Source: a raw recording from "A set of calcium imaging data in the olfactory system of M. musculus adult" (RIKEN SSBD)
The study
In vivo two-photon GCaMP imaging at several stages of the mouse olfactory system (sensory neuron cell bodies, their axon terminals in glomeruli, mitral/tufted cells), comparing activity during nasal airflow and during odors at several dilutions.

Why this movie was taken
It is one trial of a concentration series that also includes octylamine at other dilutions, 'Pna' (probably phenethylamine) and a blank. A living, tracheotomized adult mouse expresses GCaMP3 (brighter when calcium rises) in mitral/tufted cells; that these are dendrites in glomeruli is inferred. Odor: octylamine 1:900 (from the file label). Artificial sniffing, one cycle per 0.6 s (inferred). Both panels show the same 509 x 24 µm strip, 0.66 µm per pixel. Top: gray fluorescence, fixed contrast, lightly smoothed. Bottom: dF/F against the mean of 48-53 s, 4 µm blur: black no change, red +30%, yellow +80%, white +150% or more, blue -25%, cyan -50%. 207 frames, 0.106 s apart, each the mean of 3 scans, covering 48.0-69.8 s of a 73 s recording. Stimulus times were not recorded; odor onset at about 55 s is inferred from other trials of the series. No motion or bleaching correction; detector offset not subtracted.

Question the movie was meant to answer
Does mitral/tufted cell fluorescence change during this octylamine trial and, if so, where along the strip, when, and with what time course relative to the sniff cycle?

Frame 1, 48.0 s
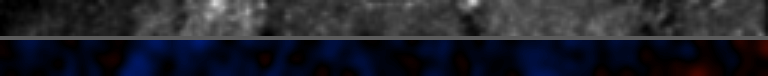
The strip probably crosses several glomeruli of the olfactory bulb, where mitral and tufted cells spread their apical dendrite tufts. In the mouse, sensory neurons sharing one odorant receptor converge on a few glomeruli and release glutamate onto these tufts, while periglomerular and other interneurons restrain them. Depolarization and spikes admit calcium, which brightens GCaMP3. The indicator rises and decays over hundreds of milliseconds, so it should blur, but perhaps not erase, a rhythm locked to the 0.6 s artificial sniffs. Airflow alone can drive some glomeruli, since many sensory neurons also respond to pressure. The trial asks which tufts octylamine, an amine, excites or suppresses beyond that background.

For now the dendrites are at rest, about 7 s before the inferred odor onset. Resting GCaMP3 fluorescence is granular, as expected of tangled fine dendrites, with one brighter territory and darker gaps that may be glomerular borders or vessels. Calcium sits close to its baseline mean: many patches are slightly below it, and a few, mostly near one end, slightly above. Such small deviations could be a phase of the sniff cycle, spontaneous activity, or noise and slight tissue motion; one frame cannot separate them.

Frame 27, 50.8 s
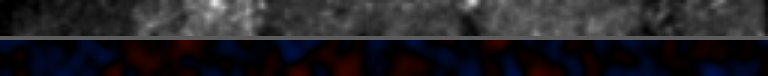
Before the inferred odor onset, the artificial sniffs already pace the tufts. Calcium rises and falls every 0.6 s, with five peaks between 48.2 and 50.5 s, by about 6-7% either way in the brightest resting territory and 2-4% in the dim end, the broad middle and the distant territory bounded by dark gaps. The opposite end barely takes part. At 49.4 s the brightest territory is on a peak, about 9% up and stopping sharply at its border; at 50.3 s it and the distant territory are near a trough.

A brightness change or tissue motion is an unlikely source: the dark gap between glomeruli hardly ripples, the dendrites stay in place, and the distant territory peaks about 0.05 s after the others. The blank trial of this series carries the same rhythm, so airflow rather than octylamine probably drives it, through receptor neurons whose activity locks to inhalation (in other work, PMC7378796). Tufts in one glomerulus share that input and are electrically coupled, so moving together is expected. No sustained response has appeared.

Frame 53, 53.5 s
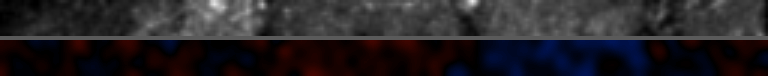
Before the inferred odor onset, airflow keeps pacing the mitral and tufted tufts, and nothing else has begun. The brightest territory peaks at 51.2, 51.8, 52.4 and 53.0 s with troughs between, swinging about 6% around baseline, while the dim end, the broad middle and the distant territory swing by 3-4%. The nearly strip-wide dip at 52.1 s is a shared trough of this cycle.

The distant territory beyond the central gap follows with a slightly later phase, by roughly 0.05-0.1 s. That lag explains the moments when neighbours show opposite signs: at 52.6 s the brightest territory has already fallen while the distant one is still slightly raised, and at 53.5 s the middle glomerulus has already risen while the distant one is still low. Glomeruli therefore seem to receive airflow drive at slightly different sniff phases, perhaps because their receptor neurons differ in mechanosensitivity or position in the nose, with local inhibition possibly shaping the delay. No territory holds a sustained rise or fall.

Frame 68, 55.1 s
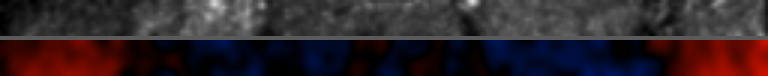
Mitral and tufted tufts at both ends of the strip have just switched on together, the first change larger than their earlier sniff-locked ripple. Up to 54.8 s their calcium stays near baseline, and the nearly strip-wide dip at 54.6 s is another sniff trough. By 55.1 s the dim end territory and the opposite one beyond the dark gaps have risen by roughly 10-15%, while the glomeruli between them stay near or slightly below baseline.

The timing fits the inferred odor onset, so octylamine carried in by a sniff has probably activated receptor neurons that release glutamate onto these tufts. Two separated territories suggest two glomeruli with different amine-sensitive receptors, possibly TAARs. Abrupt borders and unmoved dendrites argue against a brightness or focus shift. The middle glomeruli dip no deeper than before, so lateral inhibition is not shown. Whether the response lasts beyond one sniff is still open.

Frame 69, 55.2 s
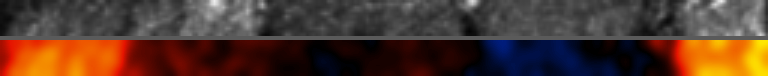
The mitral and tufted tufts in the two end glomeruli are still being driven hard: within about 0.1 s their calcium rise has climbed from roughly 10-15% to about 45-50% in the dim territory and 55-70% in the opposite one. Both rise over nearly their whole visible width and stop at the same borders, so each glomerulus seems to respond as a unit, as expected if its tufts share receptor-neuron glutamate and electrical coupling. GCaMP3 reports calcium with a lag, so this steep climb probably reflects a burst of spikes and synaptic depolarization begun slightly earlier, within one sniff. The somewhat larger rise at the opposite end need not mean stronger firing, because the uncorrected detector offset affects dF/F.

Between them, the brightest resting territory has risen to about 10% above baseline, no more than the peaks of its sniff ripple, so a response there cannot yet be told from airflow drive. The glomerulus between the dark gaps stays about 5% low, which is compatible with lateral inhibition but does not show it.

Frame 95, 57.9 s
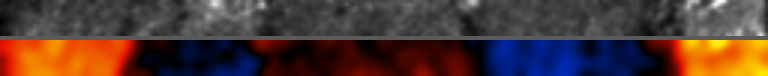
Octylamine now divides the glomeruli into three kinds of response. Tufts in the two end glomeruli hold their calcium high over about four sniffs, renewed at each one: peaks at 55.9, 56.5, 57.0-57.1 and 57.6 s decline from about 105% to 75% in the dim territory and from about 135% to 100% in the opposite one, with troughs between. The falling envelope probably reflects receptor adaptation or growing inhibition.

The brightest resting territory responds too, more slowly: its tufts reach about 40-45% by 55.7 s, then fall to near baseline by 57.4 s. This decline is slower than the indicator's expected decay, so drive probably wanes gradually, through adaptation, inhibition or a less sensitive receptor.

Tufts beyond the central gap sink 7-14% below baseline, less in the adjoining part, and lose their airflow-locked ripple, from about 4% before the odor to under 1%. Blank-trial calcium drifts about as far but keeps its ripple, so the lost ripple is the better evidence of suppression. Interneurons could silence these tufts, or octylamine could reduce their receptor input: in other work suppressed calcium here nearly always came with reduced glutamate (PMC8059884).

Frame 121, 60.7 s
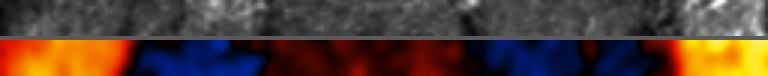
Octylamine keeps driving the two end glomeruli, renewed at every sniff. Their calcium peaks each 0.6 s (58.3, 58.9, 59.4, 60.0 and 60.6 s), at about 55-65% in the dim end and 80-90% in the opposite one, and falls to roughly 35-45% and 45-60% between. Averaged over a sniff, the dim end eases slowly while the opposite end holds near 70%. These peaks come about 0.1 s earlier in the cycle than the airflow ripple did before the odor, whereas the broad middle glomerulus keeps its old timing within 10% of baseline. Strong odor input may bring receptor neurons to threshold earlier in each inhalation.

The brightest resting territory, excited earlier, settles about 3-12% below baseline with only a faint ripple, so inhibition, an after-hyperpolarization or lost airflow drive probably follows its waning input. Beyond the central gap, calcium stays about 12% low and almost without ripple until 59.5 s, then lifts to about 6% below by 60.7 s, so suppression there may be relaxing while the end glomeruli remain active.

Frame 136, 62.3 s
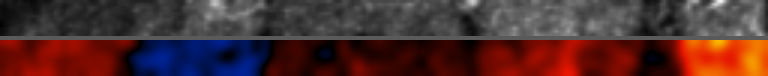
The tufts beyond the central gap have escaped suppression and now overshoot. Their calcium is still about 6% below baseline at 60.9 s, crosses it near 61.2 s and is about 15% above by 62.3 s, with the adjoining part slightly behind. This is probably release from suppression followed by rebound firing or delayed excitation. Recovery begins while both end glomeruli are still strongly active, so it does not simply mirror their decline.

Odor drive itself is probably ending. In the phenethylamine trials of this series the most strongly driven glomerulus collapses from about 61 s, and the broad middle glomerulus rises near 62 s; here the middle reaches about 15% at 61.9 s, and the dim end's sniff peaks shrink from about 54% at 61.2 s to 37% at 61.9 s, with a trough of 16% at 62.3 s. Octylamine may clear more slowly. The opposite end still swings between about 45% and 95% with each sniff. The brightest resting territory stays below baseline, with peaks near -5% and troughs near -13% as its sniff ripple returns, so suppression is not lifting everywhere.

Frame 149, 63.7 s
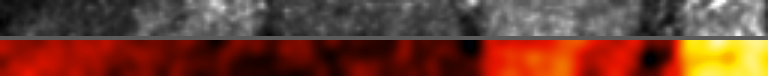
The tufts beyond the central gap are now strongly active, climbing from about 15% at 62.3 s to about 40% by 63.5-63.7 s, still bounded sharply by the gap. Release from inhibition alone should only restore baseline, so this probably includes rebound firing, delayed excitatory input or a response to odor offset, and the movie cannot separate them.

Their sniff ripple is back, but with reversed timing. Their calcium dips at 62.5, 63.0 and 63.7 s, when the opposite end peaks at about 85-90%, and crests at 62.3, 62.9 and 63.5 s, when the opposite end bottoms near 45-50%. Before the odor these tufts followed the others by only 0.05-0.1 s, so something has shifted their drive by nearly half a cycle, and no shared brightness artifact could do that.

The dim end ripples with the opposite end, but its sniff average has sunk below 20%, so it really is weaker. The brightest resting territory climbs back from about 8% below baseline to near or slightly above it, rippling with them.

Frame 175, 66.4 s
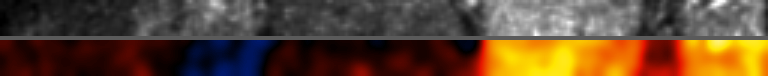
The tufts beyond the central gap keep climbing, from about 40% at 63.7 s to about 70% by 66.4 s, while the adjoining part lags at about 50%, perhaps a separate glomerulus. This climb over more than four sniff cycles makes a brief rebound burst less likely and favours slowly building excitation, like the slowly rising glutamate input seen in some mouse glomeruli (PMC8059884). Because odor delivery has probably stopped, lingering octylamine, a response to its removal or lifted inhibition could all contribute.

The opposite end, the dim end, the broad middle and the brightest resting territory swing in step every 0.6 s, with peaks at 63.7, 64.3, 64.9, 65.5 and 66.1 s. The opposite end swings between about 60% and 105%, and its sniff average has grown to about 85%; the brightest territory ripples from about -3% to +13%, a genuine return to slightly above baseline. On top of their climb, the rising tufts ripple by about 4% in opposition, cresting in each trough of the others, so a slow tonic drive and an opposed sniff phase coexist there.

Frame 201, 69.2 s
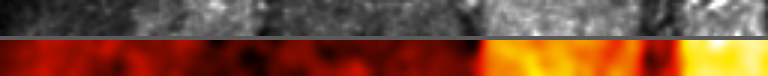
The tufts beyond the central gap have stopped climbing: their sniff-averaged calcium levels off at about 70% near 67-68 s and eases to about 66% by 69.0 s, with the adjoining part lower at about 50%. Excitation there has probably come into balance with inhibition or adaptation, though a late decline could be starting.

Sniff drive still paces the other glomeruli. The opposite end peaks at about 100-105% and falls to about 65-70% every 0.6 s, timed almost exactly as the airflow ripple was before the odor. The dim end, the brightest resting territory and the broad middle swing with it but stay weak, at most about 20%.

The plateau tufts continue their opposed ripple of about 5%, cresting at 66.4, 67.0, 67.6, 68.2 and 68.8 s, when the others are low. So regular an opposition again argues against a shared brightness artifact, and delayed input or inhibition timed by active neighbours could set it. Active glomeruli show no lasting shut-off by 69.2 s, about 14 s after inferred onset and probably several seconds after odor delivery ended, so these responses are probably partly after-effects of octylamine or its slow clearance.

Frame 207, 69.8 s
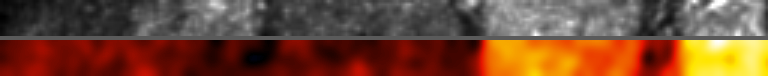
The active tufts pass through one whole sniff cycle, resolved here frame by frame. The opposite end glomerulus falls from about 100% at 69.2 s to 70% at 69.4-69.5 s, then returns to about 100% by 69.7 s. The dim end and the brightest resting territory trough and recover with it, the latter dipping only to just below baseline. A fall and recovery in roughly 0.5-0.6 s fits renewed receptor-neuron glutamate release at each sniff, blurred by the indicator. With odor delivery probably over, airflow or lingering octylamine could supply that input.

The tufts beyond the central gap do the reverse: they crest at about 70% at 69.4 s, then sink to about 56% as the others peak at 69.7 s. Opposed phases are therefore seen within a single cycle, perhaps from delayed input or from inhibition timed by neighbouring glomeruli. Their average eases only slightly, so a decline is not established. The movie ends with both strongly active glomeruli still elevated, leaving their recovery unseen.

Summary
Receptor neurons release glutamate onto mitral/tufted tufts within glomeruli, while local interneurons can restrain them; GCaMP3 reports the resulting calcium. The strip probably crosses at least five glomeruli. From 48 to 55 s most tufts rippled by 2-7% every 0.6 s, as they also did in the blank trial, so airflow probably paced them. At 55.1 s, near the inferred odor onset, both end glomeruli switched on, soon peaking at about 105% and 135%, renewed at each sniff. The brightest resting territory joined by 55.3 s, peaked near 44%, returned to near baseline by 57.4 s, then sank slightly below it. The broad middle glomerulus stayed near baseline. Tufts beyond the central gap fell 7-14% below baseline and lost their sniff ripple, crossed baseline near 61.2 s, and climbed to about 70% by 67-68 s. Meanwhile the dim end weakened to about 10-20% after 62 s, whereas the opposite end stayed high. Odor delivery probably ended near 61 s, when the driven glomerulus shuts down in the series' phenethylamine trials, so the late activity is probably partly an after-effect. Different receptor input, adaptation and inhibition probably produce these early sustained, early fading, transient and delayed responses. Both strongly active glomeruli remained elevated at 69.8 s.

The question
Yes: mitral/tufted fluorescence changes, and the movie answers where and when clearly. At 55.1 s both ends are active; at 60.7 s they remain high while the brightest territory and the tufts beyond the gap are low; by 63.7 and 69.8 s the latter are strongly excited and the dim end is weak. The sniff cycle is answered well: a 0.6 s rhythm runs through the whole movie, before, during and after the odor, although no sniff signal was recorded, so phase relative to inhalation is unknown. During the odor the end glomeruli peak about 0.1 s earlier in the cycle than before it. The blank trial shows only ripple and slow drifts of about 10-15%, so the strong onset responses belong to octylamine; they recur in the 1:8100 trial. Attribution of the late excitation is less certain, because odor timing is only inferred.

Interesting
1. Tufts beyond the central gap reverse from suppression to strong excitation, starting about 6 s after inferred onset, close to the probable odor end. Odor-offset excitation, disinhibition, slowly building glutamate input (known in other glomeruli, PMC8059884) or lingering odor could explain this. The reversal is clear, its cause uncertain; the 1:8100 trial shows only about a 10% late rise there. Repeated trials with recorded odor timing and duration, glutamate imaging and local GABA-receptor block would help.

2. These tufts lose their sniff ripple during suppression, then regain it in opposition to the other glomeruli, cycle after cycle from about 62 s to the end. Before the odor they lagged the others by less than 0.1 s. Delayed input or rhythmic inhibition could set the reversed phase. The reversal is fairly certain in this trial, but in the 1:8100 trial, where they are hardly excited, it is absent. Record airflow, change the sniff rate and compare phases using a faster indicator.

3. The dim end loses most of its response around 61-63 s while the opposite end keeps its own, although both began together. Both diverge similarly in the 1:8100 trial. Glomerulus-specific adaptation, inhibition, odor clearance or receptor sensitivity could differ. The divergence is fairly certain, its source unknown. Image receptor terminals and mitral/tufted tufts together across dilutions, monitoring odor concentration.

